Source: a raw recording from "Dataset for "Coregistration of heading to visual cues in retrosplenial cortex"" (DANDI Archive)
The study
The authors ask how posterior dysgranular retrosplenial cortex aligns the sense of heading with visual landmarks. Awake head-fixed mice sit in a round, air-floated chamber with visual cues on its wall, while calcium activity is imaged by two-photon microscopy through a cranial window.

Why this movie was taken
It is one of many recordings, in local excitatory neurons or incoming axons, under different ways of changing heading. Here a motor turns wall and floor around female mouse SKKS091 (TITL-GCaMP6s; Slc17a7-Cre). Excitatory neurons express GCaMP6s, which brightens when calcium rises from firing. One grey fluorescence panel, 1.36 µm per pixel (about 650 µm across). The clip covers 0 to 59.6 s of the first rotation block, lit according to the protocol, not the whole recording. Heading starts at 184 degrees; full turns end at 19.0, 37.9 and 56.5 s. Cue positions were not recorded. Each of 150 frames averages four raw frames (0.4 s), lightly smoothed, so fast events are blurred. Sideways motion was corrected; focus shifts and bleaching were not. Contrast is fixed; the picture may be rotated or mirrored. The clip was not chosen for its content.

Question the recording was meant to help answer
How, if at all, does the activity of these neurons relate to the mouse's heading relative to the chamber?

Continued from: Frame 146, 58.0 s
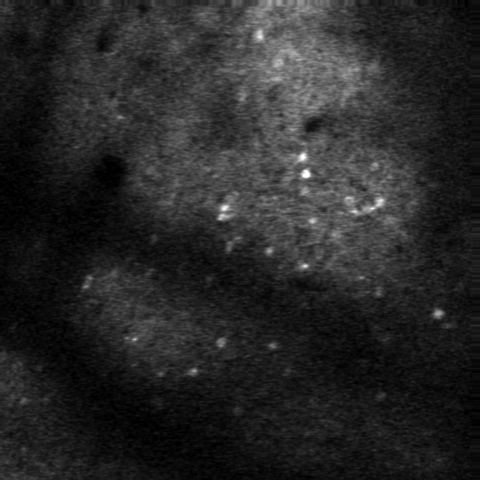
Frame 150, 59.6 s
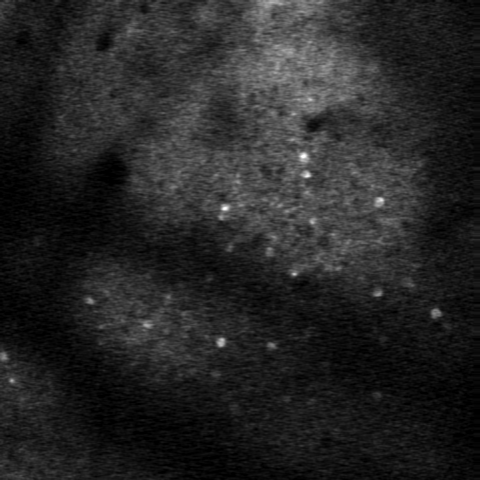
The imaged plane probably swings partway back through the cortex over roughly 30 degrees of turning, so refocusing again explains most changes among the excitatory neurons. The beaded process weakens by 58.4 s and is gone by 58.8 s, when a round soma stands at one end of it, where the remnant had been. This is probably the largest cell returning from dendrite to soma, now dimmer and with a darker centre, as expected when GCaMP6s is excluded from the nucleus. The bright soma beyond the capillary vanishes, other somata replace processes across the vascular band, and the motion-correction margin narrows without closing. The plane ends close to the one seen around 36 to 37 s.

Some spiking may be mixed in. One soma near the capillary is bright by 58.8 s as the neighbour below dims, and a cell across the band rises together with it and stays bright. Both coincide with the plane's return, so neither is secure.

As the clip ends, possible repeats across turns remain unconfirmed; the notes establish neither heading tuning nor its absence, which needs motion-screened traces of identified cells over more turns.

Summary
Excitatory retrosplenial neurons combine visual and head-direction inputs. Spikes load them with calcium, so GCaMP6s reports slow firing episodes while cues sweep past the fixed head. Activity was sparse, with about ten bright somata at 0.0 s. Different neurons rose and faded over about a second, some with their dendrites, as bursts and calcium clearance predict. In the second turn a tapered soma stayed intense from 20.8 to 28.4 s; the same cell had lit up near 8.0 s.

Two things shaped what was seen. First, shared surges, near 2, 4, 18, 24, 28.4 and 34 to 36 s, brightened many somata and the diffuse glow of dendrites and axons together, probably with arousal or movement; they were largely absent from 37 to 57 s. Second, the imaged plane changed. It stepped at 5.6 to 6.0 s, held steady until 33.2 s, jumped near 34.4 s, and never returned to either early plane. A later plane was steady from about 39 to 54 s, and another jump came at 58.0 s, with partial return.

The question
The movie answers this only in small part: firing varies among neighbours during turning, but neither heading tuning nor its absence is shown. The best test is the steady plane, where about 8 s of headings were passed twice (6.4 to 14.2 s and 25.4 to 33.2 s). Across 37 cells, activity at matched headings was no more alike (mean correlation 0.04) than at other offsets. The tapered cell was almost dark at 6.4 to 7.2 s but intense at the same headings on the second turn. The cell beside the vascular band rose at 21.6 s and again at 46.8 s, about 110 degrees apart in heading. The nearest thing to a repeat is one near-end neuron that brightened late in each turn, from 17.2, 31.6 and 55.6 s. Its onsets span about 105 degrees, and each accompanied a rise in the diffuse glow. Staggered episodes would suit different preferred headings, but one overlap of about 155 degrees could miss weak or partial tuning.

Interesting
1. Neighbouring neurons can behave independently despite the shared surges. The close pair, about 12 µm apart, is similarly bright at 36.8 s, but one member is much dimmer at 59.6 s, when the plane is similar. Inputs may be mixed at cellular scale. Confidence is moderate, since a tilt in depth could mimic this. Correlations against distance, using volumetric imaging, would test it.

2. Some neurons stay bright for many seconds: the tapered cell for over 7 s, the largest soma from 39.6 to 57.6 s. This could mean persistent firing, broad tuning or high resting indicator. Both reach the top of the display range, which hides smaller changes. Confidence in long brightness is high, in firing moderate to low. Targeted electrical recording, and comparison with a stationary chamber, would separate these.

3. The brain made the same kind of displacement twice, near 34.4 and 58.0 s, about 10 µm sideways and into a similar plane, at headings about 100 degrees apart. The diffuse glow rose as each began. One movement by the mouse could both shift the tissue and drive neurons, independently of heading. Confidence is high for the displacement, low for its cause. A static red marker, body video and rotation in darkness would test it.

